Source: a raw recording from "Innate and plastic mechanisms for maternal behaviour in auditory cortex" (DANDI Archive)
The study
Mouse pups away from the nest emit ultrasonic distress calls, and virgin females can begin retrieving them while co-housed with a mother and litter. The authors image calcium in auditory cortex neurons of female mice during tones, pup calls and calls morphed in tempo, to ask how much sensitivity to calls is innate and how experience and oxytocin shape it.

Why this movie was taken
It is one of many recordings, from several mice, testing the role of oxytocin neurons. This virgin female (OXTHALO-17, C57BL/6) had halorhodopsin in her oxytocin neurons; earlier, during co-housing, slowed calls were played while these neurons were inhibited. Imaging was 24 h after her first retrieval. Prototypical calls (most common interval between syllables) were played; the session name lists 71b, j6a and 61f. Sound times are not stored. In vivo two-photon imaging, one grey panel: synapsin-driven GCaMP6f in neurons, brighter as calcium rises with firing. About 3.9 frames per second; 232 frames, 0 to 59.14 s, excerpted from raw frames 399-632 of 1220. Three-frame running mean (0.8 s), light smoothing, fixed contrast, gamma 0.7. Motion and bleaching are not corrected, so shifts of tissue or focus can also change brightness. Scale not recorded; the clip was not chosen for its content and may be uneventful.

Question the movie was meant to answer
Do neurons in this field change their calcium signal while prototypical pup calls are played, and if so, which ones and when?

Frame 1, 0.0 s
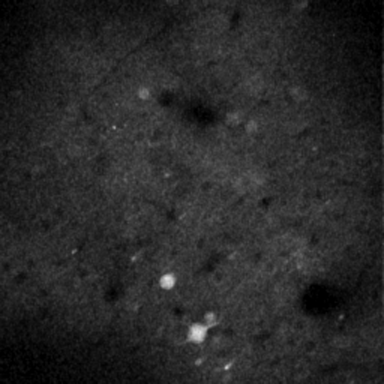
This is a patch of auditory cortex in a live virgin female, one day after she first retrieved a pup. Its excitatory neurons and inhibitory interneurons receive sound-driven input from thalamus and from one another. When a neuron spikes, calcium enters through voltage-gated channels and binds GCaMP6f, which should brighten within a few hundred milliseconds and fade over about a second. The experiment asks which cells do this during prototypical pup calls, after a co-housing in which oxytocin neurons were silenced during slowed calls.

At the start, few somata stand out from a dim, fine-grained neuropil of labelled axons and dendrites. Two are bright: a round cell and, nearby, an angular cell with processes leaving its corners, touching a fainter soma. Both lack the dark nucleus usual for GCaMP, so they may be overfilled with indicator, with high resting calcium, or interneurons firing often; one frame cannot separate these. Paler somata flank a dark, unlabelled gap, probably a blood vessel or its shadow, and a second such gap lies toward the field's edge. Small bright spots and short streaks are probably dendrites or axons crossing the plane. Most neurons are probably near rest and blend into the neuropil, so responses must appear as changes from this baseline.

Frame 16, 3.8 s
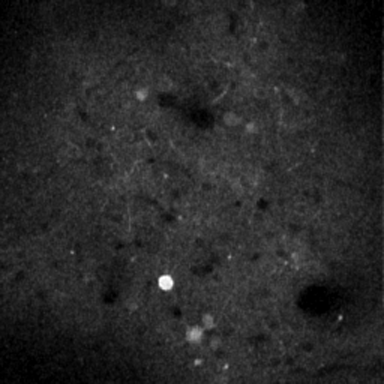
The round neuron has probably fired a burst of spikes. It dims up to 2.6 s, partly during a small movement, then roughly doubles by 3.1 s, peaks near 3.6 s and is still bright at 3.8 s, as expected if repeated spikes load the soma with calcium faster than pumps clear it. The rise first shows as a bright cytoplasmic rim around a dimmer centre, so the earlier suggestion that this cell lacks a dark nucleus no longer holds: GCaMP appears at least partly excluded from it. A shift in depth could help expose the rim, but the angular cell and its faint neighbour do not brighten with it, so this looks like one cell's activity rather than a field-wide response. Without sound times, it cannot be assigned to a call.

The angular neuron is probably clearing calcium from firing before the clip began. It loses almost half its signal by 3.8 s while most other somata hold steady. The dip near 1.3 s and rebound at 2.0 s coincide with the movement and look like a focal shift on top of that decline. Thin neurites emerging across the field at 3.8 s, as dark unlabelled profiles also sharpen, may owe something to depth as well as to calcium.

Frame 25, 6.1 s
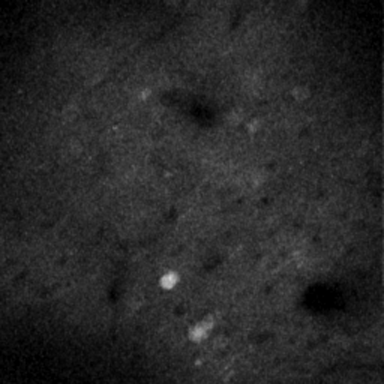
The round neuron is probably clearing the calcium from its burst as pumps and exchangers expel or sequester it. It dims modestly from 3.8 to 5.6 s while staying round and in place. It remains far brighter than its neighbours, a slow, partial decline for GCaMP6f, so it may still be firing or have a high resting level. Part of the dimming could come from depth, because fine neurites nearby fade by 4.6 s and its bright rim gives way to more even filling.

At 6.1 s the brain itself has probably moved, perhaps because the mouse shifted, tensed or breathed deeply. The round soma dims and stretches, the angular neuron smears into its neighbour, and vessels and unlabelled profiles shift and blur with them. A soma cannot change shape this way in half a second, and averaging frames during motion would smear it, so this last drop is not evidence of reduced firing. No other neuron shows a clear response, and nothing here can be tied to a call.

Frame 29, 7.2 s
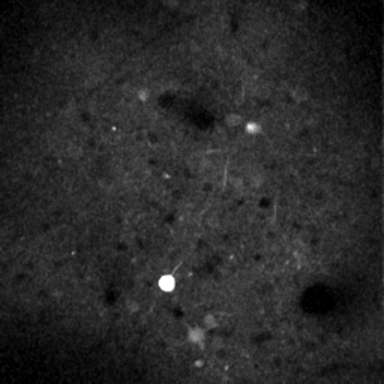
Two neurons now brighten in succession, probably from spike-driven calcium entry, but the brain is also settling into a different depth. The round neuron shows a bright rim at 6.4 s, then saturates the display by 6.7 s and stays there, hiding its peak and any decay. A straight neurite, probably a dendrite, becomes visible leaving its soma. Near the vessel, a previously pale soma barely changes until 6.7 s, then brightens at 6.9 and 7.2 s, while the paler soma between it and the vessel changes little. That selectivity favours calcium in this cell.

Refocusing probably contributes too: unlabelled profiles sharpen, thin neurites emerge across the field, and the angular neuron regains its processes without brightening much. A call or movement-related arousal could drive both cells; without sound times, neither is established.

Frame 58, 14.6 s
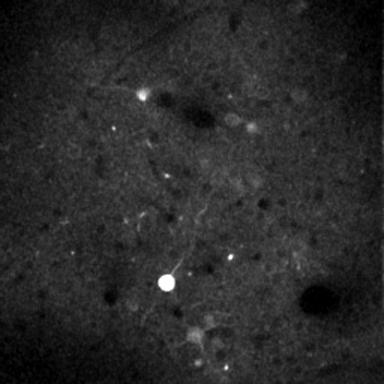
The neuron beside the vessel appears to clear its calcium quickly, fading from 7.2 to 8.4 s and staying low afterwards, roughly as GCaMP6f would after a brief burst. The round neuron still saturates the display at 9.7 s, suggesting repeated or prolonged firing. Brain movement distorts it at 10.8 s, but once its shape recovers it is dimmer at 13.3 s than at 12.0 s, as if firing had paused.

By 14.6 s it saturates again and its dendrite can be followed much farther. A different neuron, at the vessel's opposite end, brightens together with its long process, so both have probably fired. Two spots between the vessel and the round neuron brighten together by 11.8 s and then fade, probably parts of one or two active neurites. A third punctum, beyond the round neuron, brightens with them and stays bright as the round neuron dims, so it is probably a bouton or dendrite of another cell.

The neurites seen at 7.2 s vanish by 8.4 s while dark profiles hold, so calcium probably lights neurites too, although a micron-scale depth shift could also hide them. Links to calls remain untestable.

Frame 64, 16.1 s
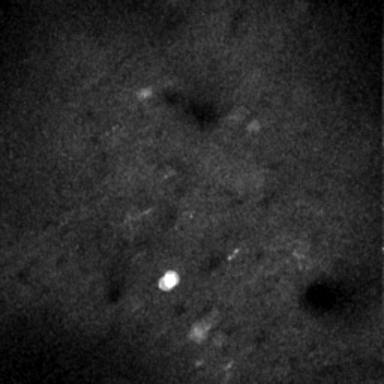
The round neuron probably keeps a high calcium load in its soma while its thin dendrite clears. The dendrite fades from 14.6 s and is nearly gone by 15.4 s, with the soma still saturating the display. Thin dendrites have more membrane per volume, so their pumps usually lower calcium faster. The vessel-end neuron and its process also dim by 15.6 s, as expected after a brief burst. Yet the angular neuron's processes and nearby neurites fade too; dark profiles stay fairly sharp, but a small depth drift could still contribute.

By 15.9 s the brain jolts sideways by a fraction of a soma's width, probably from a movement by the mouse. The round neuron and a bright punctum double along the same diagonal because averaging blends old and new positions; no second cell has lit up. The soma stays saturated even when so diluted, so its real signal lies well above the display ceiling. Further dimming elsewhere cannot be read as clearance.

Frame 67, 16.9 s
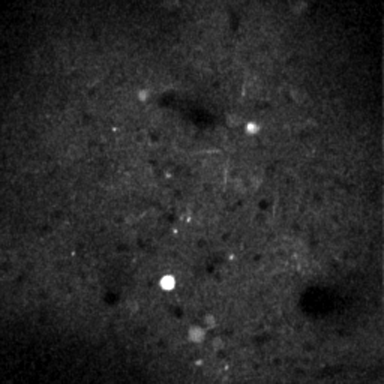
The neuron beside the vessel is probably firing again. It is the cell that brightened at 7.2 s, and after staying pale through 16.4 s it rises slightly by 16.6 s and sharply by 16.9 s, while the paler soma between it and the vessel does not. Dark unlabelled profiles had largely sharpened by 16.6 s, before most of this rise, so refocusing alone explains it poorly and spike-driven calcium entry fits better.

Both of this cell's rises follow a brain movement within about a second. Arousal or motor input to auditory cortex could therefore drive it, as could a call; a return to the same depth may also add to the signal.

Thin neurites appear across the field at 16.9 s, from active processes or the settling plane. The round neuron regains a single outline, still saturated, so its firing cannot be read. The angular neuron separates from its neighbours without brightening, and the reappearing puncta mostly reflect recovered position and focus.

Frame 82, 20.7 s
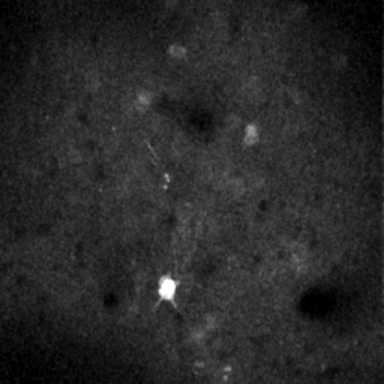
The neuron beside the vessel probably finishes its burst and clears calcium. It peaks near 17.4 s, and by 19.5 to 20.0 s it is dimmer, with the neighbouring dark profiles sharp again after a brief jolt at 18.9 s. This supports a real transient. Thin neurites seen at 17.4 s are gone by 18.2 s although those profiles hold, so at least some neurite brightening was probably calcium.

Two spots between the vessel and the round neuron then light up together by 19.5 s and stay bright at 20.0 s, as they did at 11.8 s. They are probably parts of one active neurite, since a thin streak at 20.7 s runs from one toward the other; its owner is unknown.

A soma beyond the vessel has probably fired. It is invisible at 20.0 s and clear at 20.2 s, while the tissue has not yet moved and dark profiles are still sharp. By 20.7 s a larger movement has changed the depth, so its decay cannot be followed. The round neuron, still saturated, now shows several dendrites, so it is multipolar, and the angular neuron fades; those two changes reveal anatomy rather than firing. None of these events can be tied to a call.

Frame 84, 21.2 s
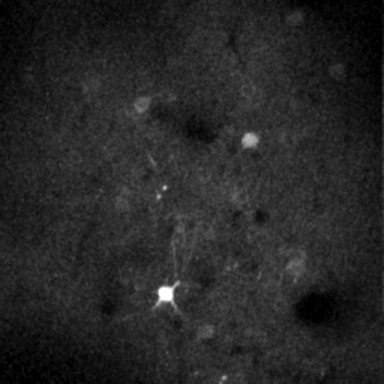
The brain is probably still being carried to a new depth by the movement, so most of this half-second shows a different slice through the cells rather than new firing. The tissue has also slid sideways by more than half a soma's width. By 21.2 s the soma beyond the vessel has gone, a pale soma at the field's edge has slid into view, and a thin dark branching profile, perhaps a capillary, has appeared.

The round neuron's blurred, doubled outline resolves into a compact soma with processes leaving several corners, strengthening the multipolar reading. Pyramidal cells cut through their basal dendrites can look similar, so this does not identify an interneuron. Thin neurites extend from near it toward the vessel, but may belong to other cells. It remains saturated.

The neuron beside the vessel becomes rounder and evenly filled, as if the plane grazed its cytoplasm, so its brightness is not good evidence of another burst. The central spot nearer the round neuron resolves into two dots, and its partner remains as a faint streak pointing toward them. An oblique or branching neurite cut at another depth could look like this, so the one-neurite reading still stands.

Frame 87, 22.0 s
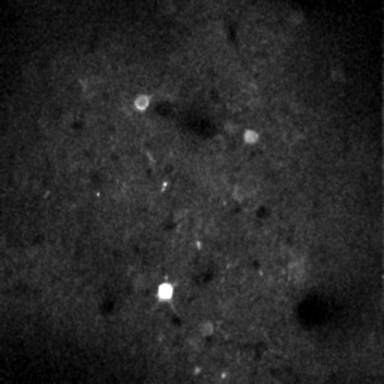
The brain is probably moving back toward its earlier depth, so the plane again cuts these neurons at different levels. Between 21.5 and 22.0 s the round neuron loses most of its dendrites while its soma grows wider. Calcium clearance would not widen a soma, so the plane has probably moved from its dendrite-bearing edge toward its middle. It stays saturated, hiding its firing.

The neuron at the vessel's far end changes most: blurred and faint through 21.8 s, it is a crisp ring at 22.0 s, with GCaMP in the cytoplasm and excluded from the nucleus. Its rim is brighter too, so it may have fired, but dark profiles sharpen at the same moment and refocusing could suffice. If the rim fades while the plane holds, a transient becomes likelier.

The neuron beside the vessel keeps its fairly even fill and shows no clear new rise. The two dots of the central neurite close up and other puncta appear, as expected for oblique neurites recrossing the plane. No call response can be identified.

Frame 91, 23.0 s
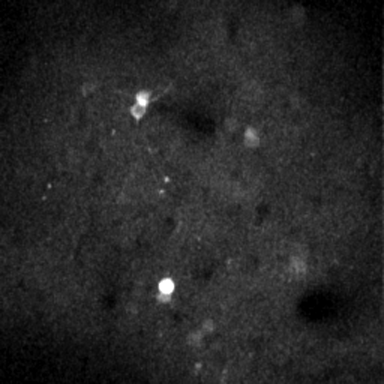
The neuron at the vessel's far end has probably fired, loading both its soma and its process with calcium. Its rim brightens by 22.3 s as the process appears, and both strengthen by 22.5 s. The round neuron and the cell beside the vessel stay where they were without a matching rise, and several unlabelled profiles remain visible. The same soma and process brightened together at 14.6 s, so spike-driven calcium entry is now likelier than the refocusing offered at 22.0 s. Its doubled rim at 22.3 s means local tissue movement could still contribute.

From 22.8 s the brain jolts again, probably from a movement by the mouse. By 23.0 s this neuron shows a filled bright lobe above a ring, and the round neuron has a pale copy offset the same way. Averaging blends two positions, probably at different depths, so neither copy is evidence of a new cell. The transient's decay is therefore hidden, as is any relation to a call.

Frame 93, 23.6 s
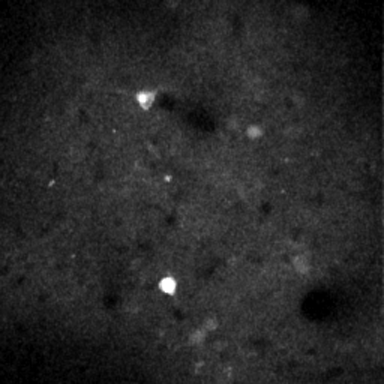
The brain has probably settled after the jolt, but at a slightly different depth. By 23.3 s the ring below the neuron at the vessel's far end and the pale copy of the round neuron have both gone. This supports reading them as doubled positions rather than newly active cells. One of the two central dots vanishes with them; it had lain at nearly the same offset as the ring, so it was probably a blended copy too.

The far-end neuron is now a single angular soma with thin processes leaving two corners. It still carries a high calcium load: its bright area shrinks to one side by 23.6 s, leaving a dimmer rim, but that bright part stays near the display ceiling. Two left-hand puncta merge into a short streak and a dark profile beside the soma sharpens, so depth is still drifting and explains the change of shape better than clearance does.

The neuron beside the vessel becomes rounder and slightly dimmer, with no new rise. The round neuron remains saturated, and no call response can be identified.

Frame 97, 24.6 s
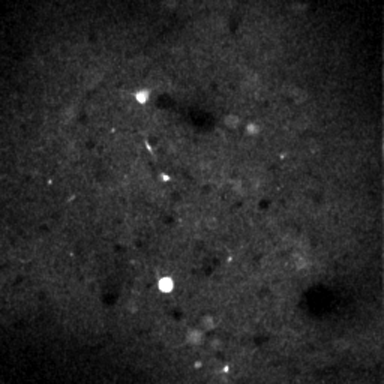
The brain is probably easing back to an earlier depth, so the plane recuts many cells at once. From 24.1 s unlabelled profiles sharpen and multiply, and the blurred patch below the round neuron resolves into separate pale somata. The paler soma next to the vessel also gains a clear outline. Spike-driven calcium would not sharpen unlabelled structures, so refocusing must account for much of this.

The far-end neuron loses its dim lower rim by 24.1 s and then shows a bright, fuller soma, so it has stayed loaded with calcium or fired again.

The paired central neurites return by 24.3 s, one as a streak pointing toward the other. Both are now several times brighter than at 18 s, when the same dark profiles were in focus, so they have probably been active again. They also lit together at 11.8 and 19.5 s, as one oblique process would. Scattered puncta brighten too, and there depth and calcium cannot be separated.

The round neuron stays saturated, the neuron beside the vessel shows no clear rise, and no call response can be identified.

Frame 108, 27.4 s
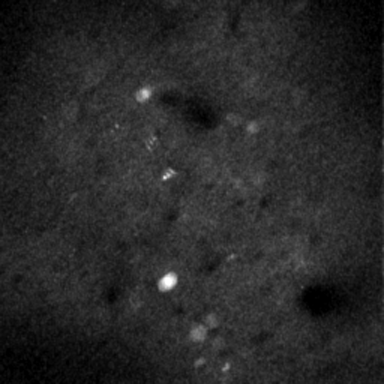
The cortex holds still for about two seconds, and most neurons show no new calcium response. From 25.6 to 26.9 s dark profiles stay sharp while the far-end neuron and the paired central neurites remain bright. At a matching depth near 18 s the neuron was about three times dimmer and the neurites four to five times dimmer, so strong filling with indicator cannot explain this. GCaMP6f should fade noticeably over that time after one brief burst, so they probably keep firing. The round neuron stays saturated, hiding its firing.

A soma at the field's edge, beyond the vessel, brightens by 25.6 s and fades over the next second as other cells hold steady. It has probably fired, but a small jolt at 25.1 s and its edge position leave this uncertain.

At 27.4 s the brain moves again. Each central neurite appears as three parallel copies, because averaging blends three positions, so the far-end neuron's dimming at that moment cannot yet be told apart from clearance. No call response can be assigned.

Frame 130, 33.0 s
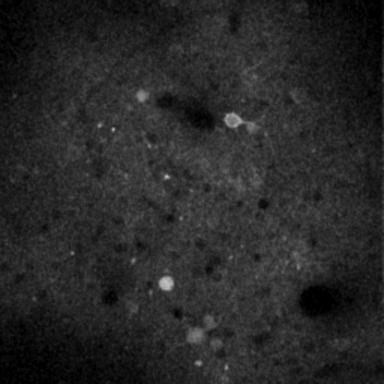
The paler neuron next to the vessel, quiet until now, has very probably fired. It is faint through 32.0 s, but by 33.0 s its cytoplasm forms a bright ring around a dark, GCaMP-poor nucleus, and a thin process, probably a dendrite, reaches toward the neuron beside it. That neighbour does not brighten, and unlabelled profiles were about as sharp at 28.4 and 30.2 s without any ring, so refocusing is a poor explanation. This is the clearest single-cell transient so far. Because this cell can evidently respond, its earlier silence while its neighbour brightened strengthens the case for selective firing then.

The round neuron drops below saturation, from 28.4 to 30.2 to 33.0 s, as its outline stays compact, so it is probably firing less and clearing calcium. The far-end neuron and central neurites dim too, suggesting calcium contributed to their persistent brightness, though drift or bleaching could add. Jolts near 29.2 and 31.2 to 32.0 s precede the new transient, so arousal remains as possible a cause as a call.

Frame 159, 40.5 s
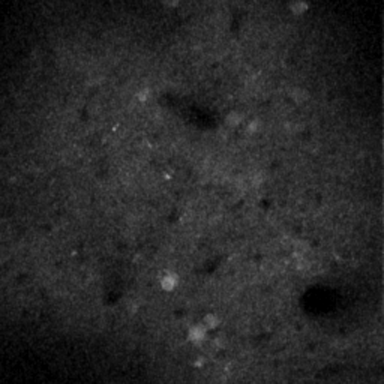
The paler neuron next to the vessel is clearing its calcium, which completes the transient seen at 33.0 s. Its thin process is gone by 34.3 s, while its soma fades through 35.6 s and is faint by 37.9 s. Dark profiles are sharp at both later times, so pumps and exchangers lowering calcium explain this better than drift, and the case that it fired is now stronger. The round neuron also keeps declining slowly.

Separate neurites probably become active in turn. One between the vessel and the round neuron appears by 34.3 s, brightens unevenly and fades by 39.2 s. A longer, hooked one is faint at 36.9 s, clear at 37.9 s and almost gone at 39.2 s, with comparable focus at those last two times. Neither can be traced to a soma.

A movement near 36.4 s blurs the field, and a soma at the field's edge brightens with it. That soma stays bright once profiles sharpen at 37.1 s and loses about half its signal by 38.2 s with the tissue still, so it has probably fired. At 40.5 s the plane shifts again: profiles blur and a second edge soma brightens, so its rise is ambiguous, and the round neuron's frayed outline does not show reduced firing. No call response can be assigned.

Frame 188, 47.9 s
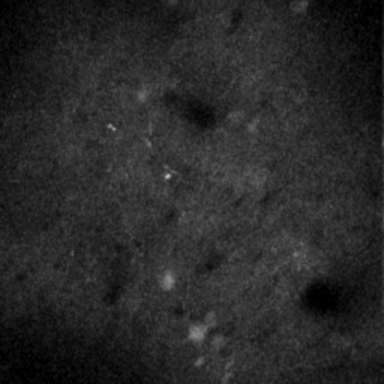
A neuron beyond the vessel has very probably fired. Its soma is absent at 40.5 s, bright at 41.7 s and gone by 43.0 s. Unlabelled profiles are equally sharp at 46.6 s without it, so a brief calcium load explains this better than refocusing. It sits where a soma lit up at 20.2 s, so this is probably the same cell firing a second time. The edge soma that brightened at 40.5 s peaks just before it, near 40.7 s, and loses almost half its signal by 42.5 s with the tissue still, so it has probably fired too.

Separate neurites also probably carry short calcium transients. A punctum near the round neuron brightens at 42.2 s. Fragments appear at 43.0 s between the vessel and the paired puncta, and a beaded segment below the cells beside the vessel is bright only near 44.0 s, while profiles stay sharp through 45.3 s. Their parent cells are unknown.

The round neuron holds a steady, unsaturated level from 41.7 to 46.6 s, so it is probably firing little above baseline; the two cells beside the vessel also show no clear burst. At 47.9 s the plane shifts: profiles blur, the angular neuron regains its processes and the round soma elongates, so those changes are not activity. Without sound times, none of the transients can be assigned to a call.

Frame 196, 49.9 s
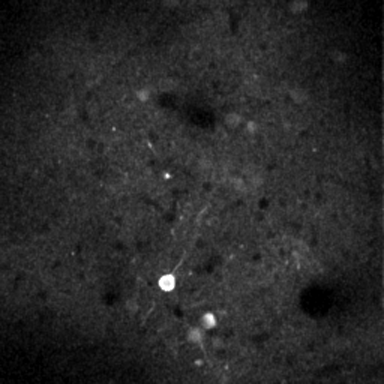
Two neurons have very probably fired in quick succession. The once-faint soma touching the angular neuron brightens first, clearly by 49.2 s. The round neuron then jumps between 49.2 and 49.7 s from a modest level to saturation, and a dendrite lights up from its soma, in line with neurite segments farther out. Refocusing is a poor explanation, because dark profiles were already sharp at 48.6 s while both cells were dim, and the angular neuron does not brighten comparably with them.

Calcium reports first in the round neuron's cytoplasm, as a bright rim around a dimmer centre that is still filling at 49.9 s. Calcium entering the nucleus more slowly could do this, as could glow from cytoplasm above and below. The burst at 3.1 s also began as a rim.

Shared input could drive both cells, but movement until about 48 s leaves arousal as plausible as a call.

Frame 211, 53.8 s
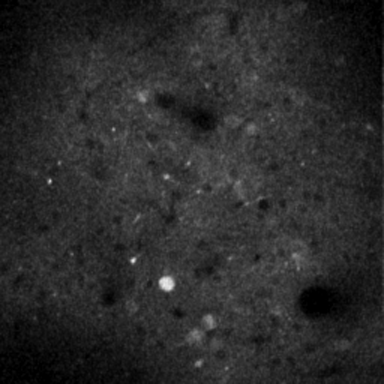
The two neurons that fired near 49 s are clearing calcium at different rates, which supports reading both events as real transients. The soma touching the angular neuron loses most of its rise by 51.2 s, leaving a low tail after dark profiles sharpen again at 52.5 s, as after a brief burst. The round neuron loses its dendrite by 50.7 s, but its soma falls below saturation only around 52.5 s. Its thin dendrite probably clears faster than its larger soma, or it kept firing longer than its neighbour. A small movement at 50.7 to 51.2 s blurs both somata and may have hastened the apparent dendrite loss.

The neuropil itself then brightens. Between 53.3 and 53.8 s it rises by almost a tenth across most of the field, most strongly around and beyond the vessel, and new neurite fragments and a punctum near the round neuron light up with it. Another punctum, farther out, had appeared by 52.5 s. The other vessel's lumen does not brighten and dark profiles stay sharp, so a light or focus change explains this poorly. Many local axons and dendrites have probably become active together, as a shared input would cause. A call is one candidate, but without sound times it cannot be tied to one.

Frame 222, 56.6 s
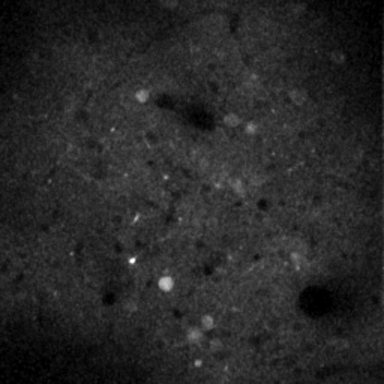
The field-wide neuropil activity peaks at about 54.0 s and is nearly gone by 55 s, a course of about one second that suits a brief synchronous input followed by calcium clearance. The far-end neuron then roughly doubles its signal by 55.3 s, before the next small movement, and loses most of that by 56.4 s, so it has probably fired weakly. A pale soma near the edge brightens with it, which could be activity or a slight depth change.

The round neuron is probably still clearing calcium from its burst near 49 s. Its soma dims from 53.8 to 56.6 s, more than seven seconds after the rise. A small movement distorts it at 55.6 to 56.1 s, but it is compact and still dimmer at 56.6 s.

Fine processes also appear to be active at different times. A segment beside a round dark profile disappears by about 55 s, just as a beaded one below the cells beside the vessel appears; that one is strongest near 55.3 s and nearly gone at 56.6 s. The distant punctum fades too. The punctum near the round neuron and the streak above it dim together, then brighten sharply by 56.6 s. One neurite crossing the plane twice could do this, or returning depth. No call response can be assigned.

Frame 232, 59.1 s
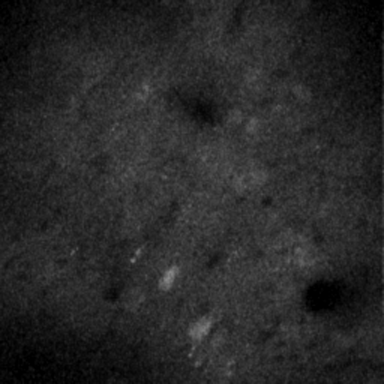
The round neuron has stopped declining but probably has not returned to its earlier resting calcium level. Its soma holds about the same brightness from 57.9 to 58.6 s, roughly one and a half times its level in the quiet seconds before the 49 s burst, so it may still be firing at a modest rate. The two cells beside the vessel and the far-end neuron show no clear rise.

Fine processes still change separately. After a small movement near 57.1 s, the streak fades to almost nothing by 58.4 s, while the punctum below it shrinks but stays bright, so their joint brightening at 56.6 s probably owed something to depth. A row of beads, perhaps axonal boutons, replaces a single spot below the angular neuron by 58.4 s. Dark profiles are sharp then, so calcium is possible, but a slightly different plane could do the same.

At 59.1 s a large brain movement smears somata and vessels along one diagonal, so their dimming is not reduced firing. The clip thus shows mostly sparse, separate transients in a few neurons, with one brief field-wide rise in the neuropil near 54 s, but without sound times cannot show that pup calls drove any.

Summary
Neurons in this auditory cortex fire sparsely and mostly at different times. Spikes admit calcium, GCaMP6f brightens, and pumps and exchangers then clear the load. The round neuron is the most active: it probably bursts near 3.1 s, saturates the display for most of 6.7 to about 27 s, declines slowly to about 40 s, bursts again at 49.2–49.7 s, and levels off by about 56 s still roughly one and a half times above its earlier quiet level. The neuron beside the vessel probably fires near 7 and 17 s, and the far-end neuron near 14.6 s, for about five seconds from 22 s, and weakly near 55 s. The paler neuron next to the vessel fires by 33.0 s and has cleared by 37.9 s. A soma beyond the vessel lights up at 20.2 and again at 41.7 s, edge somata near 37 and 40.7 s, and the soma touching the angular neuron by 49.2 s. The angular neuron enters the clip bright and probably clears calcium over the first ten seconds; its later changes mostly reflect focus. Separate neurites also brighten briefly. Near 54.0 s the neuropil brightens across most of the field for about a second. Repeated brain movement recuts cells at new depths (16.1, 20.7–23.0, 59.1 s).

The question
Partly. The movie shows that a few neurons and, once, the neuropil change their calcium signal, but not that pup calls cause it. The best single-cell evidence is the paler neuron next to the vessel (32.0–37.9 s), the round neuron with the soma touching its angular neighbour (48.6–53.3 s) and the soma beyond the vessel at 41.7 s, where unlabelled profiles stay sharp across key comparisons. The neuropil rise of about a tenth at 53.3–54.5 s, with a vessel lumen that does not brighten, is the only clear sign of many processes acting together, so it is the first event to compare with the sound times. In three companion recordings no movement-free neuropil rise was as large. The earlier events of the neuron beside the vessel and the far-end neuron are less secure because movement accompanies them. Most labelled cells show no clear response. Without sound times, calls, spontaneous firing and arousal cannot be separated, and one animal without a control cannot reveal an oxytocin effect.

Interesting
1. The round neuron holds high calcium for about 20 s, with a dip near 13 s, and takes about seven seconds to decline after 49 s. It may be a tonically firing interneuron, or a cell with strong indicator buffering. The long elevation is fairly certain; its cause is not. Cell-type labelling and targeted recording during imaging would separate these.

2. Somatic transients tend to follow brain movement. Of 16 onset times, 10 fall within 1.5 s after a movement begins, against about 6 expected when the movement times are shifted (chance about 0.02, but about 0.08 with a looser definition of movement). Arousal or motor signals may drive these cells, though refocusing could contribute; confidence is low to moderate. Movement does not rule out calls: in other mice, brief body twitches occur spontaneously but sounds also trigger them, and a subset of auditory cortex neurons is modulated with spontaneous ones [PMC13326863]. Sound times, body and pupil video and a calcium-independent red marker would test it.

3. Two central spots, joined by a streak in some frames, brighten together near 12, 20 and 24–27 s and are dim at matching depth in between. They are probably one neurite, an axon or dendrite of a cell outside the plane, active in repeated bouts; other neurites flash alone (34–39, 43–44, 55 s). Calcium is likely, but the source is unknown. Fast volumetric imaging with sparse labelling could trace them.

